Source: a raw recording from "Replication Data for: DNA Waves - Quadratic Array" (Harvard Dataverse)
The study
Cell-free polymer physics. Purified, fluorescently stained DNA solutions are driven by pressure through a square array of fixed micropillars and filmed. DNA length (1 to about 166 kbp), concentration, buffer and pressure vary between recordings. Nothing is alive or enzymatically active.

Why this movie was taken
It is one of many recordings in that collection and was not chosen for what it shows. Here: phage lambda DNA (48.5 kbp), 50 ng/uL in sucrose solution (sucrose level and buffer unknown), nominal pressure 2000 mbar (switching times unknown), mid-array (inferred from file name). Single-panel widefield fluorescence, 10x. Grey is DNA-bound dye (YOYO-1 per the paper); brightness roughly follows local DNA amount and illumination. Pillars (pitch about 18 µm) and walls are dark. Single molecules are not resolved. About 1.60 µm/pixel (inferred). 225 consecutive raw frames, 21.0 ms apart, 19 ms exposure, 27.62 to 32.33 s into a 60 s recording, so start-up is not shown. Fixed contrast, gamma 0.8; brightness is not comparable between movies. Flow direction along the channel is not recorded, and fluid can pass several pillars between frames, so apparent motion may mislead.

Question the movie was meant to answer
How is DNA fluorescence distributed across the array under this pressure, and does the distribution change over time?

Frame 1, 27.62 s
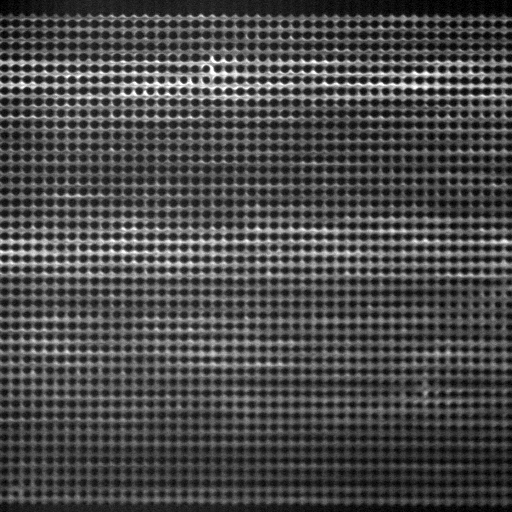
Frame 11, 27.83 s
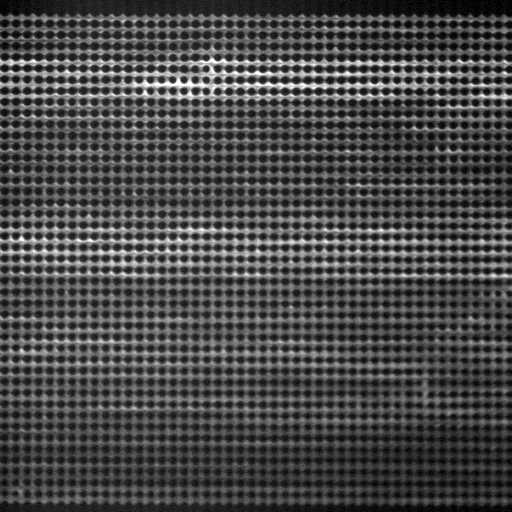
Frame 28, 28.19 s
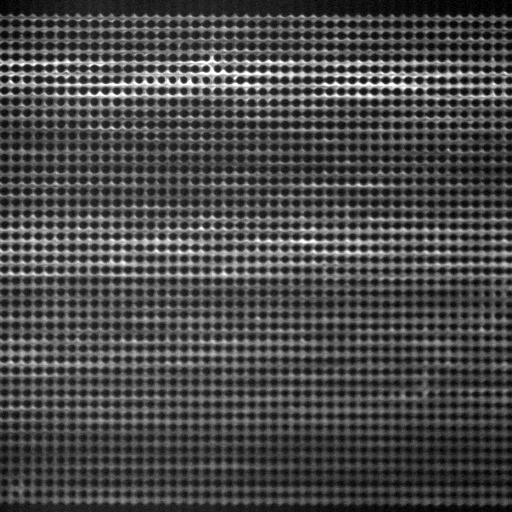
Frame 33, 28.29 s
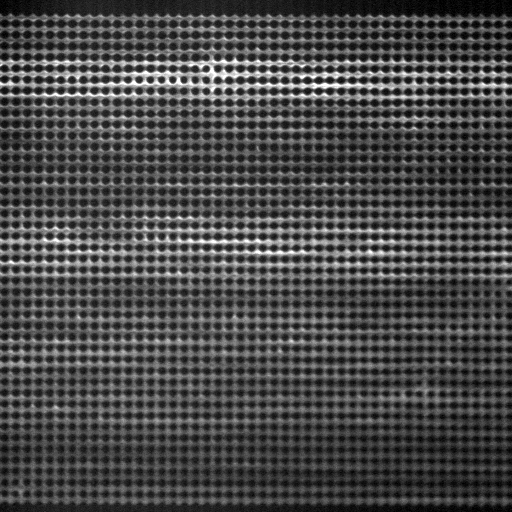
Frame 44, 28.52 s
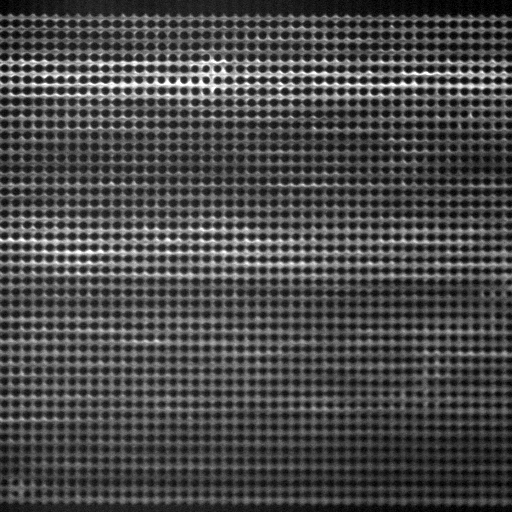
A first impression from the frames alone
DNA-rich lanes survive many exchanges of fluid without a resolved regular wave. Seen: both bands keep their rows for 4.7 s while streaks and packets pass through them. At the measured speeds the solution in view was replaced roughly ten times or more, so the lanes must be continually re-imposed. Known: at higher lambda DNA concentration, square arrays showed regular travelling waves (PMC10893274), whereas this sample probably lies below overlap. Inference: persistent lanes with irregular pulses could be a distinct state below the wave regime, or just the imprint of uneven inflow or upstream clogging.

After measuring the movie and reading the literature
Bright DNA lanes are probably upstream streams passing through
Two bright DNA streams stay in the same pillar rows for all 4.7 seconds of one movie while the fluid in view is replaced about ten times, most likely because the DNA enters the view already arranged in streams and is carried straight through.

What could not be tested comes first: there is no inlet view, flow start-up, flow reversal, second chip or DNA-free control. What made the streams is therefore unknown, and everything below rests on one movie.

Seen: two bright streams of DNA run along the array, one near the upper wall and one mid-channel. Each is brighter than the lanes between in 225 of 225 frames. The lane profile barely changes (mean correlation 0.97), although contrast rose by about a tenth as other lanes dimmed. Fluid moves right to left at roughly 18 to 27 pixels per frame; one bright object gave 18. The fluid in view was replaced about 8 to 12 times, as the first reader said. Flicker grows in proportion to brightness (r=0.96), as moving DNA should and stuck stain alone would not. No regular wave was found: spectral peaks matched a lane-scrambled null, while a planted 2% wave was recovered and a 1% wave was missed.

The reader argued that the lanes must be continually re-imposed, by a state below the wave regime or by uneven inflow. The pixels favour inflow. All ten band lanes are bright on average where fluid enters, nine of them in every frame, and the lane profile there matches the exit side (0.95). Contrast does not grow consistently downstream: it falls in three of four upper lanes and rises in some mid lanes. Slow brightness changes arrive on the left one transit time after the right in 33 of 44 lanes, against 11% of mismatched pairs. That test is weaker lane by lane: 15 of 44 are also above the null's correlation limit, only 3 of the 10 band lanes are, and two band lanes fail the lag. DNA this long diffuses about a micron or less sideways during a crossing (established value, my estimate), so a steady inflow pattern needs no re-imposing within the view. The fixed defect near the top disturbs DNA locally but lies downstream of lanes that are already bright.

Nearest known work, from the same group, already remarks that flow-aligned stripes in wave-free conditions are most likely sample concentration fluctuations plus viscoelastic focusing in the inlet channels (PMC10893274). Its DNA was eight times more concentrated, about four times overlap; this sample is probably near half overlap (inference, as sucrose and buffer are unknown). What remains new is only the lane-by-lane measurement. The Lab on a Chip paper itself could not be opened. Elastic sorting further upstream in the array is not excluded. The lanes are real; their likely cause is ordinary.

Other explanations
1. Lanes maintained by elastic effects within the array, a sub-wave state: about 10%. For: persistence, unsteady pulses, weak neighbour coupling, lanes failing the lag test. Against: no consistent contrast growth along the flow. Contrast falls from right to left in 3 of 4 upper lanes (y=62 is unchanged) and rises in 3 of 6 mid lanes (y=219, 230, 241) and marginally in y=252. Not excluded upstream of the view.
2. Static illumination or stuck stained DNA as main cause: about 3%. Against: fluctuation scales with brightness, streaks move at flow speed. A broad lighting gradient is real.
3. The bright fixed defect at x about 210, y about 60-90 makes the upper band: about 3%. Against: all four upper lanes are bright upstream of it in 225 of 225 frames. It does disturb DNA locally and leaves a fixed trace in the y=74 kymograph.
4. Bright rows are slow rows: about 2%. For: brightness-speed correlation -0.51. Against: bands (about 24-25 px/frame) match the lanes between (25); the lower half is faster, 29.
About 2% for something else.

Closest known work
Nearest: PMC10893274 (opened), same group, quadratic array 44 pillars wide, lambda DNA at 400 ug/mL, about 4x overlap. Same: flow-aligned stripes without waves, described as most likely sample concentration fluctuations plus viscoelastic focusing in the inlet channels; a waving quadratic array averages to no local bias. Different: eight times more DNA, 2x view, and the cause is a caption remark. Left as new here: only a lane-by-lane measurement of persistence and transport lag, at lower concentration, in one movie.
PMC10603618 (opened): triangular pillars, 400 ug/mL, stable depleted zones before waves; no persistent inflow lanes found in passages read.
PMC9611613 (opened in passages): long DNA in deflection arrays; no lanes found there.
De et al. 2017, 'Lane change in flows through pillared microchannels': cited, not opened; a lead only.

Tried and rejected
Unsmoothed lane cross-correlation locked onto multiples of the 11 px lattice; replaced by normalised, pitch-smoothed correlation and one tracked object. Estimated speed depends on lag, so a range is given. The lag test was first run on three lanes only; extended to all 44 with a mismatched-lane null, which weakened it to 33 of 44 (31 of 44 with heavier smoothing). Spectral peaks at 0.6-1.9 Hz rejected as waves because the scrambled null gave equal peaks. Brightness linked to slow speed, defect origin, stuck stain and illumination rejected as main causes. Pillar-centre brightness correlates only 0.30 with neighbouring lanes.
Could display or excerpting make it? Fixed contrast and gamma change ratios but cannot create rows; I inverted gamma 0.8, without knowing the black level, so contrast ratios are approximate. Time averaging did not make the lanes: they are seen in every single frame. Depth is projected, so lanes at different heights cannot be separated. The 4.7 s excerpt of a 60 s recording cannot show lifetime or formation.

